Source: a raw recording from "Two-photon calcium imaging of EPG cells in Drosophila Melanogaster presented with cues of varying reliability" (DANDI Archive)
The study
The authors image EPG (head-direction, or compass) neurons in head-fixed Drosophila walking on an air-supported ball, with visual and/or wind cues of varying reliability, to ask how cue reliability shapes the head-direction signal and how cues are combined and learned.

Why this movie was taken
It is one of many recordings, not chosen for what it shows. Adult female, fly 5, 60D05/GCaMP7f; GCaMP brightens with calcium, a proxy for activity. The protocerebral bridge runs across the frame; each half maps the full circle of directions. Top: fluorescence. Bottom: rise above each pixel's 20th percentile in this clip; leftover brain movement also shows there. Two-photon, mean of 12 planes (no depth), 3 volumes averaged per frame, about 0.33 s apart, 0-59.46 s; smoothed, motion-corrected, rotated 90 degrees, perhaps mirrored; no bleaching correction; scale not recorded. Closed-loop bright stripe until 19.8 s, then darkness. Heading on the ball (cumulative degrees, sampled every 1.5 s): near 0-20 until 7.5 s, -143 at 18 s, -74 at 19.5-21 s, -255 at 24 s, about -250 to 28.5 s, -149 at 33 s, about -168 at 37.5-42 s, -33 at 46.5 s, about -54 at 48-55.5 s, -84 at 58.5 s.

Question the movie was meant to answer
How does EPG activity across the bridge relate to the fly's turning, with the stripe and in darkness?

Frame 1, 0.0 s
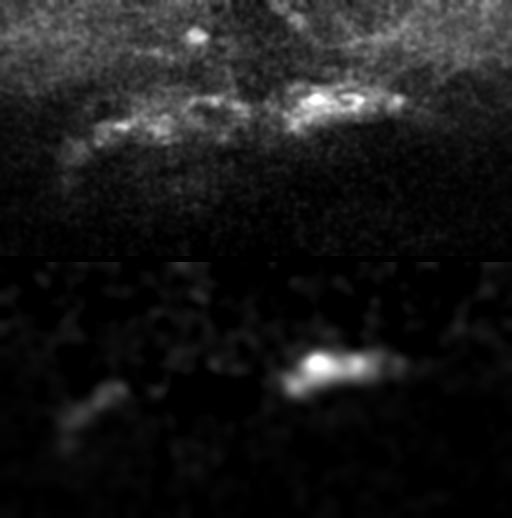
EPG neurons are the fly's compass cells. From other work, each takes input in one wedge of the ellipsoid body, where visual ring neurons contact it, and sends an axon to a glomerulus of the protocerebral bridge, the structure imaged here. Recurrent excitation and broad inhibition, partly through Delta7 neurons in the bridge, keep activity in one bump, while PEN neurons carrying turning signals push it around the ring. Because each bridge half maps the full circle, one heading should give two bumps that travel the same way along the bridge. The stripe anchors the bump; once it goes dark, the network must update heading from self-motion alone.

At this moment, with the stripe on and heading near 0-20 degrees, GCaMP7f reports strong calcium in the medial and middle glomeruli of one half and a weaker rise at the lateral end of the other. That medial-lateral pairing fits a single heading represented twice. The remaining glomeruli of the weaker half carry baseline fluorescence but almost no rise, as expected if inhibition confines the bump. The inequality between halves may reflect uneven expression, imaging geometry or asymmetric drive; one frame cannot separate these, or show that the bump follows heading.

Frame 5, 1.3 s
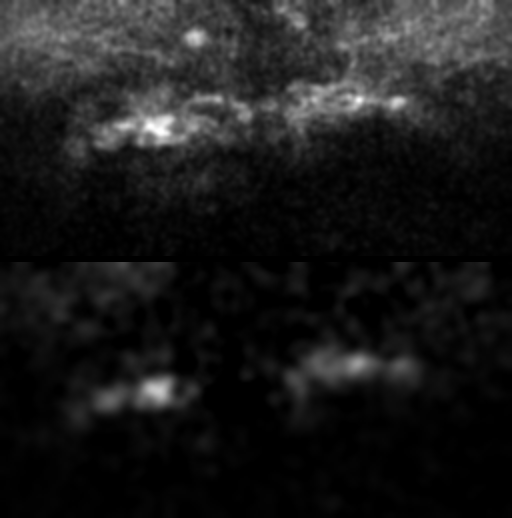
The compass bump appears to be sliding along the bridge. In the half that started weaker, EPG activity moves from the lateral end toward the middle, where a glomerulus begins to brighten by 0.3 s and becomes that half's strongest. In the other half, the medial glomeruli dim while a more lateral one rises modestly. One peak thus approaches the midline as the other leaves it, the same direction along the bridge, as expected when one ring bump is represented twice. The bridge stays in place, so tissue motion is an unlikely cause.

PEN input is probably exciting the next wedge while inhibition lets the old one fall silent; the gradual fade also includes slow calcium and indicator decay. The shift is roughly one glomerulus, nominally about 45 degrees in a half-bridge map, yet sampled heading stays near 0-20 degrees, so a turn of matching size is not established. The imbalance between halves has reversed as the bump moved, which fixed glomerulus-by-glomerulus differences in labelling or imaging could produce without any change in drive.

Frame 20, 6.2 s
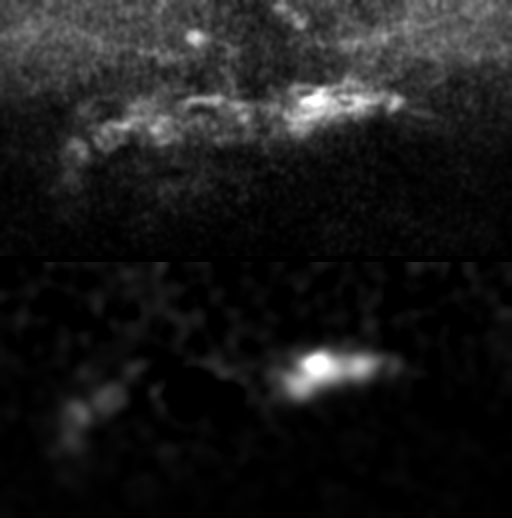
The compass bump reverses and returns close to where it began. EPG activity first continues its earlier course, with the middle glomerulus of one half peaking around 2 s and activity spreading toward the midline by 2.9 s, while the other half dims. From 3.6-3.9 s, calcium instead builds in that other half's medial glomeruli. Both copies brighten in place until 5.2 s; by 6.2 s the first half's middle glomerulus has fallen near baseline, leaving weak lateral activity. Both halves again shift together, supporting one heading represented twice.

At its furthest the bump lies about 80-100 degrees from its starting place, yet heading reads 10 degrees at 1.5 s and 4 degrees at 3.0 s, both while the bump is displaced. A brief turn between samples therefore cannot account for it, and the compass seems to have left the fly's heading for about two seconds with the stripe on. PEN or other network input probably pushed it away, and visual ring-neuron input may have helped pull it back, since from 4.5 s the bump again agrees with heading to within about 20 degrees.

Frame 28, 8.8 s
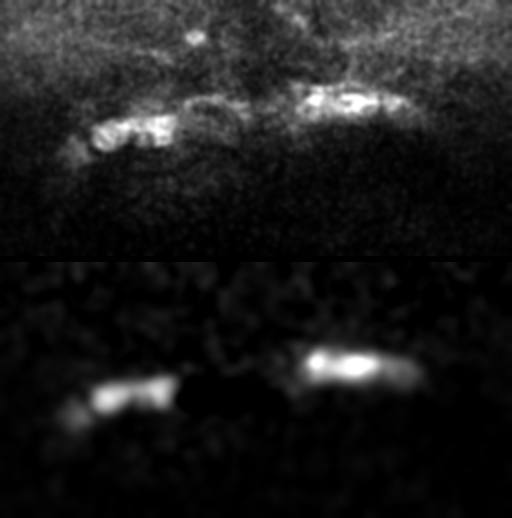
The compass bump holds still, then starts a fast move in the same direction as its first excursion. Until 7.8 s, EPG activity stays in the medial and middle glomeruli of the stronger half, matching the steady heading of 17-20 degrees and suggesting that recurrent excitation, with the stripe as anchor, is sustaining the bump. By 8.5 s the glomerulus nearest the midline is dimming. By 8.8 s two middle-to-lateral glomeruli of the other half have brightened sharply, while the stronger half's peak has stepped laterally. Both copies thus move the same way along the bridge.

PEN input signalling a turn is probably recruiting the next wedges as inhibition silences the trailing one. Heading falls from 17 degrees at 7.5 s to -52 at 9.0 s, and the bump moves by a similar amount over the same time, so this is the compass following the start of a real turn. The weaker half's gain looks far larger than the other's loss, but much of that difference disappears when each glomerulus is compared with its own baseline; brighter labelling there probably explains most of it.

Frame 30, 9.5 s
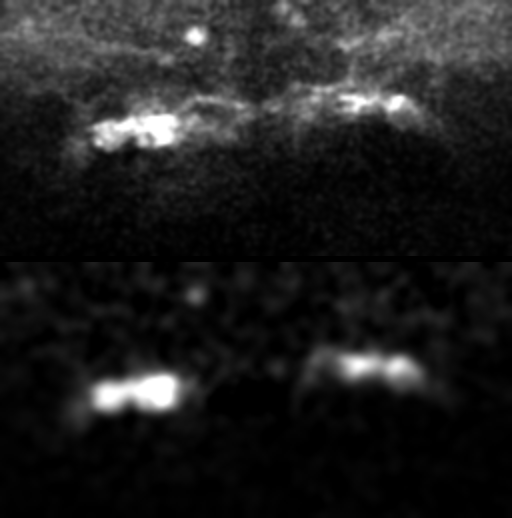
The compass bump keeps moving in the direction it took at 8.5-8.8 s, by roughly another glomerulus or a little less. In the half that started weaker, EPG calcium rises in the more medial of the two active glomeruli, which leads by 9.5 s, with a faint rise just beyond it; the lateral-end signal fades. In the other half, the glomerulus nearest the midline falls away while the next lateral one rises to nearly match the middle one. Matched gain at the leading edge and loss at the trailing edge show the bump being relocated on the ring, rather than all EPG neurons becoming more active.

Sustained PEN drive from one side probably keeps recruiting the next wedge, while inhibition quiets the one behind. The fly is turning: heading goes from -52 degrees at 9.0 s to -77 at 10.5 s, and the bump's place agrees with it to within about 10-15 degrees. The peak is again stronger in the initially weaker half, as during the first excursion. Relative to baseline the rises in the two halves are similar, which favours uneven labelling or imaging over unequal drive.

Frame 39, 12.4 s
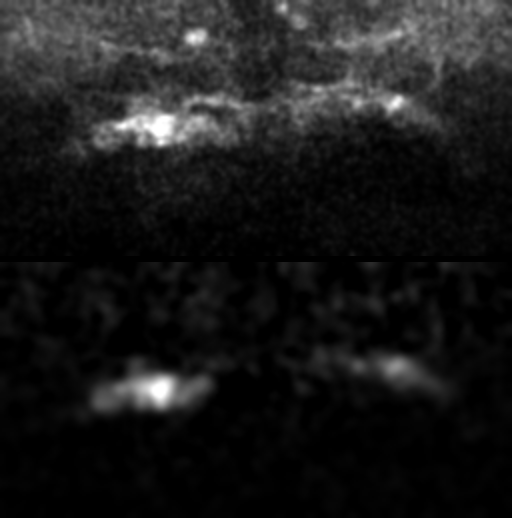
The compass bump nearly stalls, then weakens while edging a little further the same way. Through 11.8 s, EPG activity stays centred on the same middle glomerulus of the initially weaker half, apart from a brief faint rise in the next medial one at 9.8-10.1 s, and its partner in the other half moves little. By 12.4 s the signal has dropped, clearly in the other half and slightly in the initially weaker one: the trailing glomeruli fade most, while in the initially weaker half the next medial glomerulus rises modestly. In the other half, the more lateral glomerulus now leads, with weak signal toward the lateral end.

The stall is not simply the fly holding still: heading still moves from -77 degrees at 10.5 s to -107 at 12.0 s, so the bump falls about 25 degrees behind before its late step. PEN drive was probably too weak to move it at first, leaving recurrent excitation and the stripe to hold it. In other work, EPG bump amplitude grows with rotational speed, partly through dopamine released by ExR2 neurons (PMC9729112), so the weakening may reflect slower turning or walking. Baseline fluorescence in the quiet glomeruli persists, so wholesale focus loss is unlikely.

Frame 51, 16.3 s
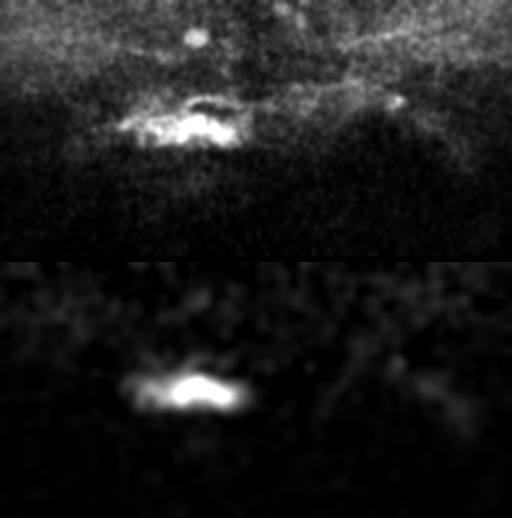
The compass bump first sags and creeps, then surges as it takes its next step. EPG calcium falls in both halves by 13.7 s; it stays low in the other half and recovers only unevenly through 15.7 s in the initially weaker one, where activity creeps toward the midline and the lateral trailing glomeruli fade. By 16.3 s that half's medial glomeruli have brightened abruptly, and the faint partner in the other half has shifted toward its lateral end. Both copies still move the same way, so this is mostly relocation plus a gain in bump strength.

The pace fits the fly's turning. Heading creeps from -111 degrees at 13.5 s to -114 at 15.0 s, then reaches -140 at 16.5 s, and the bump, after holding within about 10 degrees of heading, steps by roughly 30 degrees in the same window. Recurrent excitation probably sustained a weaker bump during the slow phase, then renewed PEN drive pushed and strengthened it. The surge is strongly one-sided in absolute signal, but the other half's lateral glomeruli have dim baselines and rise by a comparable factor, so labelling or imaging explains much of the difference. Bridge and neighbouring structures stay put, arguing against tissue motion.

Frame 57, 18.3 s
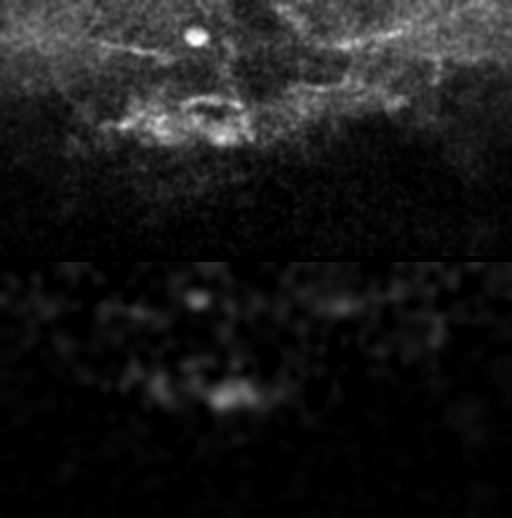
The compass bump holds its new place, briefly broadens backward, then loses most of its strength. EPG activity stays in the medial glomeruli of the initially weaker half through 17.0 s. By 17.6 s calcium has risen again in the trailing, more lateral glomeruli, but the bump has not clearly relocated. Between 17.6 and 18.3 s the signal collapses to a weak rise nearest the midline, and the other half's faint lateral partner disappears.

The bump's travel from lateral end to medial glomeruli since the start is roughly what the -140 to -143 degrees of 16.5-18.0 s predicts, supporting heading tracking. Net heading changes by only about 3 degrees over that time, so the backward spread at 17.6 s does not mark a sampled turn; a small back-and-forth movement or a passing widening of the bump would fit. The collapse coincides with this lull and probably means falling excitation, with indicator decay setting its pace. Neighbouring processes sharpen as the bridge dims, so a small focus shift may contribute.

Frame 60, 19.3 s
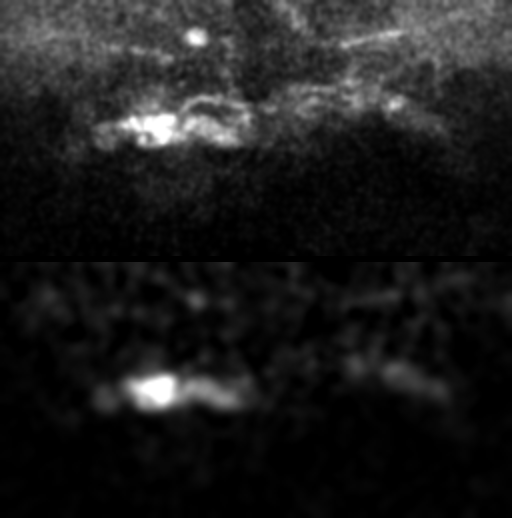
The compass bump reverses and regains its strength as the fly turns back. EPG activity stays weak in the medial glomeruli of the initially weaker half until 18.9 s, when a faint rise appears in the middle ones. By 19.3 s those middle glomeruli have brightened sharply, leaving modest medial activity behind, and the other half's lateral partner has reappeared. The peak shifts by one to two glomeruli, close to what the turn from -143 degrees at 18 s to -74 degrees at 19.5 s predicts, with the stripe still on.

PEN drive from the opposite side probably recruited these wedges, helped by the moving stripe, while slow indicator decay prolongs the trailing signal. One averaged frame cannot distinguish a rapid sweep from a jump. Slight focus recovery may add to the brightening, but would not by itself relocate the peak.

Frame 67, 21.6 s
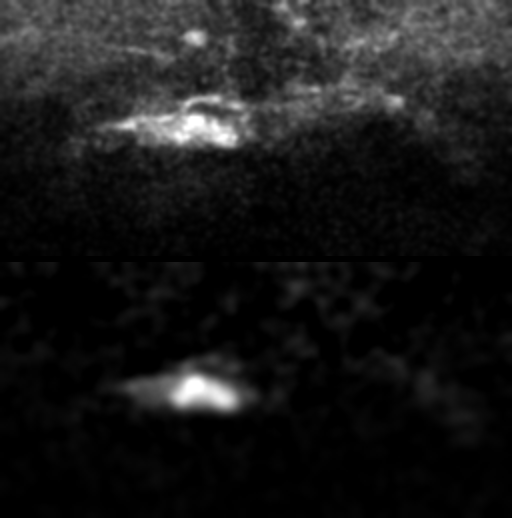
The compass bump survives the loss of the stripe and starts moving again in the negative-heading direction, now without a visual anchor. EPG activity settles in the middle glomeruli of the initially weaker half by 19.6 s and holds through 19.9 s, just after darkness begins. Medial glomeruli then brighten strongly by 20.3 s, giving a broad peak at 20.9 s, and the middle ones fade by 21.6 s. The other half's partner spreads toward its lateral end and nearly disappears, so both copies again move together.

Recurrent excitation probably sustains the bump while PEN drive recruits the leading wedges; slow calcium decay contributes to the broad peak. The direction fits the turn that takes heading from -74 degrees at 21.0 s to -196 at 22.5 s. Yet the bump is already some 50 degrees ahead when heading still reads -74 at 21.0 s. An unsampled turn that had ended would not leave that gap, so either the network slipped as the stripe went dark, or the two records differ by a fraction of a second at the start of a fast turn.

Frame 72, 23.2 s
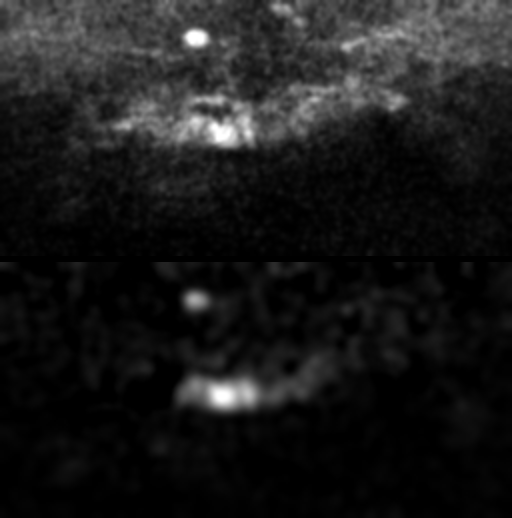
The compass bump keeps moving in the negative-heading direction without the stripe and reaches the wrap-around point of the bridge map. In the initially weaker half, EPG activity peaks nearer the midline by 21.9 s while the middle glomeruli fade. From 22.2 s the peak barely moves and is weaker, but a faint rise appears in the other half's medial glomeruli and spreads a little laterally by 23.2 s. That half's copy had run off its lateral end, so re-entry beside the midline is what a ring folded onto two half-bridges predicts.

PEN drive from self-motion is probably recruiting the wedges across this seam as inhibition quiets those behind. The travel fits the fast turn from -74 degrees at 21.0 s to -196 at 22.5 s and on toward -255: near 22.5 s the bump's place agrees with heading to within about 20 degrees, so self-motion alone is keeping the compass close to true and random drift is unlikely. A compact structure outside the bridge brightens steadily, so a focus shift may exaggerate the faint rise and contribute to the weakening.

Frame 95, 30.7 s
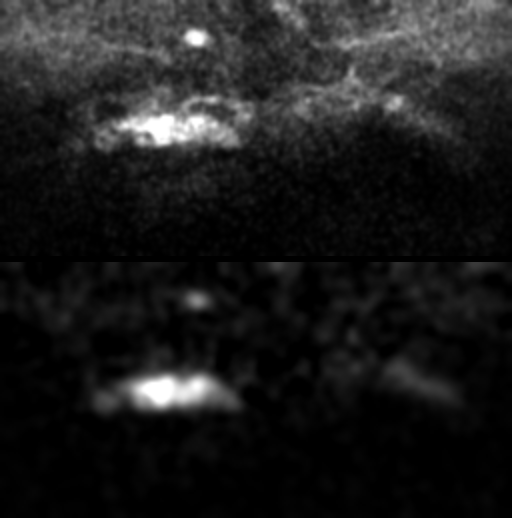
The compass bump fades to a weak, nearly stationary state at the midline, then regains its strength and reverses. By 24.5 s, EPG calcium has dropped and straddles the medial glomeruli of both halves, staying weak there through 28.1 s while heading holds between -255 and -246 degrees. Its place on the ring agrees with that heading to within about 15 degrees, after several seconds without a stripe. By 29.4 s, the medial-to-middle glomeruli of the initially weaker half have brightened sharply. By 30.7 s its peak is more lateral, the other half's medial signal is gone and its lateral partner is back.

Low self-motion drive probably left recurrent excitation sustaining a faint bump, then opposite-side PEN drive pushed it back. The direction fits the turn through -221 degrees at 30.0 s to -168 at 31.5 s. The bump goes too far, however: by 30.7 s it is near the middle glomeruli that went with -74 degrees under the stripe, some 70 degrees ahead of the fly, suggesting excess gain or slip in the self-motion update.

The outside structure dims while the medial signal persists, making focus shift a weaker explanation for the faint rise beside the midline.

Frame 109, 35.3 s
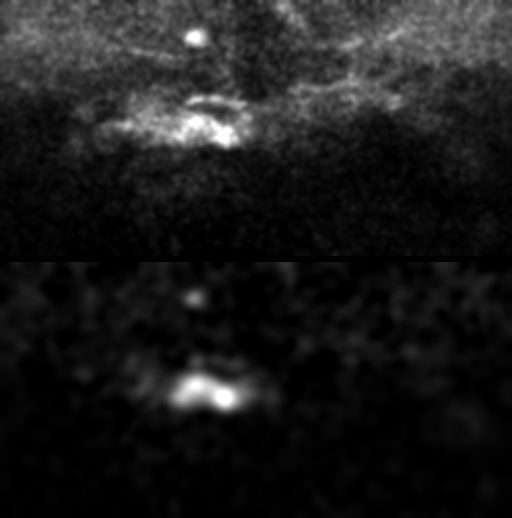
The compass bump continues its positive-direction swing, weakens briefly, then reverses fast without the stripe. In the initially weaker half, EPG activity edges toward the lateral end while the other half's partner spreads medially by 31.4 s. Calcium drops in both at 32.3 s and rebounds at 33.0 s, with the bump at its most lateral. By 33.7 s activity is broad and centred more medially; by 35.3 s it sits in the medial glomeruli and the lateral partner has gone.

PEN drive probably switched sides near 33 s, with indicator decay broadening the pattern mid-reversal. The bump comes back by about 100 degrees, roughly two glomeruli, while heading goes only from -149 degrees at 33.0 s to -161 at 34.5 s and -182 at 36.0 s. It stood some 60-70 degrees ahead of heading at both 31.5 and 33.0 s, so a turn missed between samples does not explain the overshoot; a transient compass error does.

By 34.5 s the bump agrees with heading again to within about 15 degrees, with no stripe to correct it, which makes lasting drift less likely.

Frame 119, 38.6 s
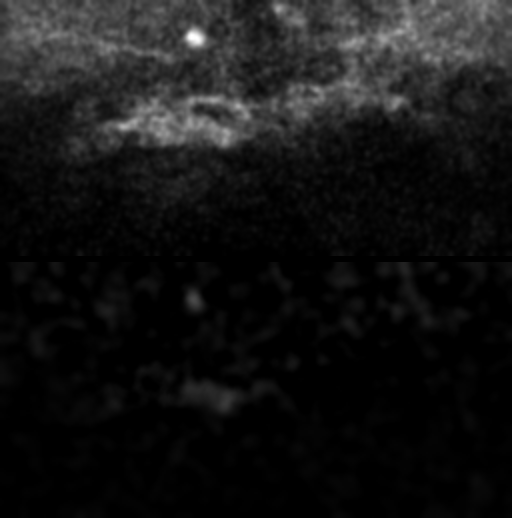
The compass bump stays put and fades almost to baseline, without a stripe to refresh it. EPG calcium in the medial glomeruli of the initially weaker half falls steeply between 35.3 and 36.3 s. At 36.9 s a weak rise spreads across the middle and lateral glomeruli of the same half, then mostly retracts to the medial ones by 37.6 s; only a trace remains there at 38.6 s. No partner is clear in the other half.

The fly has probably slowed or stopped: sampled heading settles at -168 degrees from 37.5 s, and earlier weak states also coincided with steady heading. Less self-motion drive would leave recurrent excitation holding a faint bump, with indicator decay shaping the fall. The brief spread may be a small PEN-driven push or a momentary loosening of inhibition, but the peak never relocated. The bridge outline remains clear, so gross focus loss is unlikely. The medial position suits -168 degrees, further weakening the case for lasting drift.

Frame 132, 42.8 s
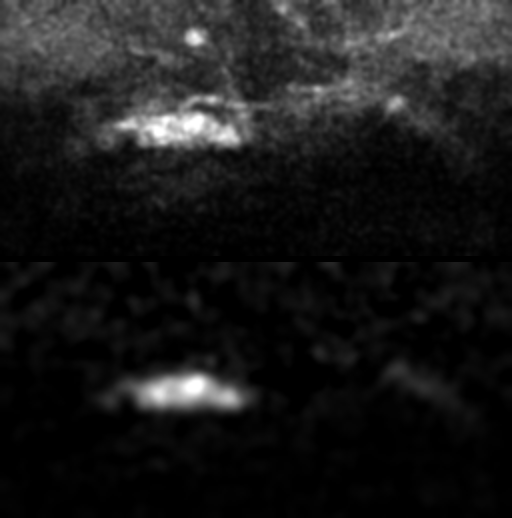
The compass bump nearly disappears, then reignites in the place where it faded, so the heading memory appears to survive the quiet period. EPG calcium flickers near baseline in the medial glomeruli of the initially weaker half and is barely detectable at 40.5 s. By 42.1 s those glomeruli brighten sharply; by 42.8 s activity is much stronger and extends laterally into the middle ones. The peak stays nearly in place, while the other half's lateral partner reappears, as expected for one broadened bump.

Weak recurrent firing, too low for this measure to resolve, probably held the position, since no stripe was there to restore it. Renewed walking may then have raised EPG excitation. The lateral spread is in the positive direction and may be PEN drive starting the turn from -168 degrees at 42 s to -33 at 46.5 s, but the medial glomeruli have not dimmed, so the bump has broadened rather than relocated. Neighbouring structures change little, making refocusing an unlikely cause.

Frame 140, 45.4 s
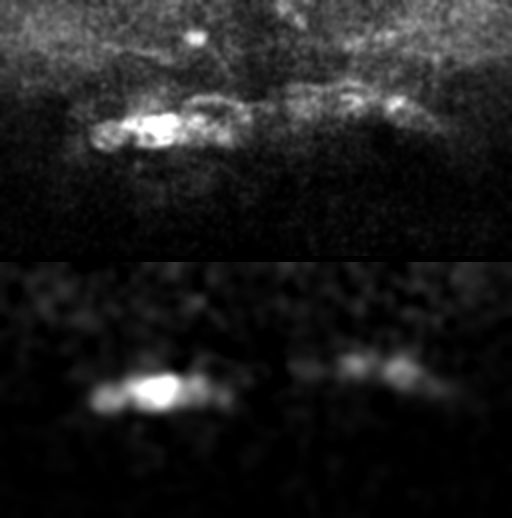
The compass bump fails to follow the first part of a turn, then jumps in the positive-heading direction and nearly catches up, still in darkness. EPG activity spans the medial and middle glomeruli of the initially weaker half through 44.1 s, strengthening at 43.1 s and sagging at 43.8 s; the lateral spread then retracts and the peak slips back to the medial glomeruli at 44.4-44.8 s. By 45.1 s the peak has moved to more lateral glomeruli, and by 45.4 s the lateral end has joined while the medial ones fade. The other half's partner spreads medially and brightens, so both copies move together by about one to two glomeruli.

Heading has meanwhile gone from -169 degrees at 42.0 s to -104 at 43.5 s and -82 at 45.0 s, a turn of almost 90 degrees. At 44.8 s the bump still lies about where it reignited, so most of that turn had not been registered. PEN drive was probably too weak or too brief to carry the bump over, until a stronger push recruited the lateral wedges at once. After the jump the bump is within about 30 degrees of heading, so the correction is real but late.

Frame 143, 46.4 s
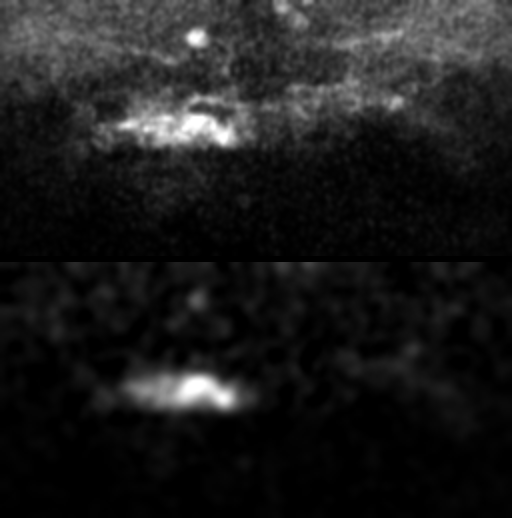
The compass bump reverses and slides back in the negative-heading direction, by one to two glomeruli in about a second. In the initially weaker half, the lateral end fades first while medial calcium builds. By 46.1 s the old and new peaks are nearly equal, and by 46.4 s the medial-to-middle glomeruli lead over a fading lateral trail. The other half's partner fades almost completely, as it did when the bump was here before.

The fly's net turn is the other way: heading rises from -82 degrees at 45.0 s to -33 at 46.5 s while the bump retreats by about 60 degrees. The two therefore end more than 100 degrees apart, where they had been within about 30 degrees a second earlier. Side-switched PEN drive could still be recruiting the medial wedges, with inhibition and slow indicator decay shaping the trailing fade, but it would be signalling a turn the heading record does not show. A path-integration or network error in darkness is the likelier cause; misaligned records are not, because bump and heading kept time within about a second through earlier turns.

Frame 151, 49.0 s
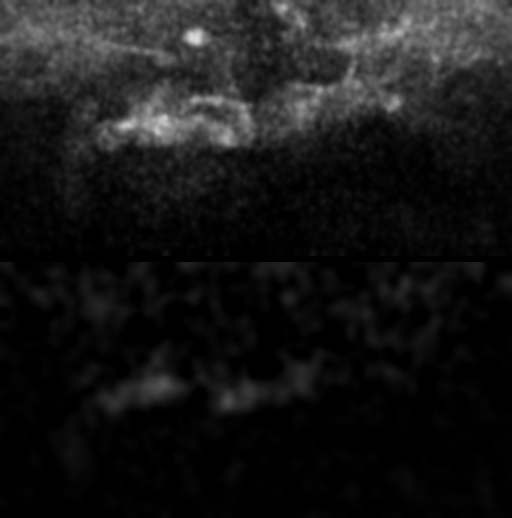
The compass bump edges further in the negative-heading direction, then fades as the fly's heading settles. In the initially weaker half, EPG activity first concentrates in the medial-to-middle glomeruli as the lateral trail dims. It weakens from 47.4 s, and the glomerulus nearest the midline leads by 48.0 s. By 49.0 s only faint, split activity remains: some near the midline, some in the middle-to-lateral glomeruli, and some in the other half's medial glomeruli.

The small shift fits the turn from -33 to -54 degrees, and the fade resembles earlier weak states at steady heading, probably from reduced self-motion drive. The final pattern could be a weak bump starting to relocate in the positive direction while its old position decays. However, neighbouring processes sharpen as the bump fades, so a focus shift may contribute.

At 48.0 s the peak lay where it was near -143 degrees under the stripe, although heading was settling near -54; a brief overshoot therefore looks less likely than accumulated path-integration error.

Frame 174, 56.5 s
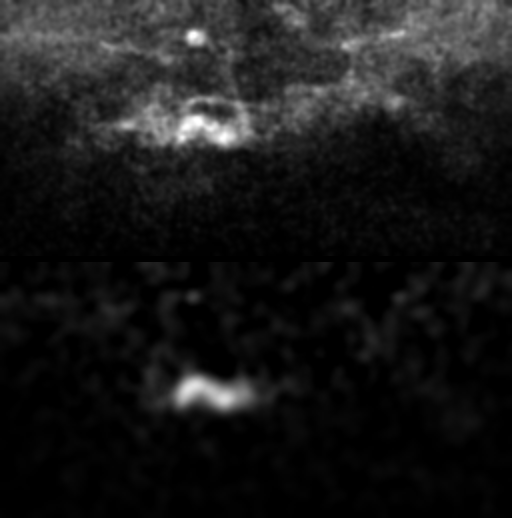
The compass bump fades below detection for several seconds, then reignites strongly near its last clear position, still in darkness. EPG calcium leaves only a faint rise in the other half's medial glomeruli at 50.3 s, stays near baseline until 53.9 s, and shows a weak, scattered rise in both halves at 55.2 s. By 56.5 s the medial and medial-to-middle glomeruli of the initially weaker half are bright, with no clear lateral partner.

The silence coincides with steady heading near -54 degrees, so reduced self-motion drive probably left recurrent firing too weak to resolve. Renewed movement, perhaps starting the small turn to -84 degrees by 58.5 s, may have restored excitation. A neighbouring compact structure dims and recovers too, so focus may have changed slightly, but that would not create so local a peak.

The place matches 46.4-48.0 s, suggesting that memory and its apparent offset from heading persisted. The faint split pattern at 49.0 s therefore led to no lasting relocation, though an unseen excursion and return remains possible.

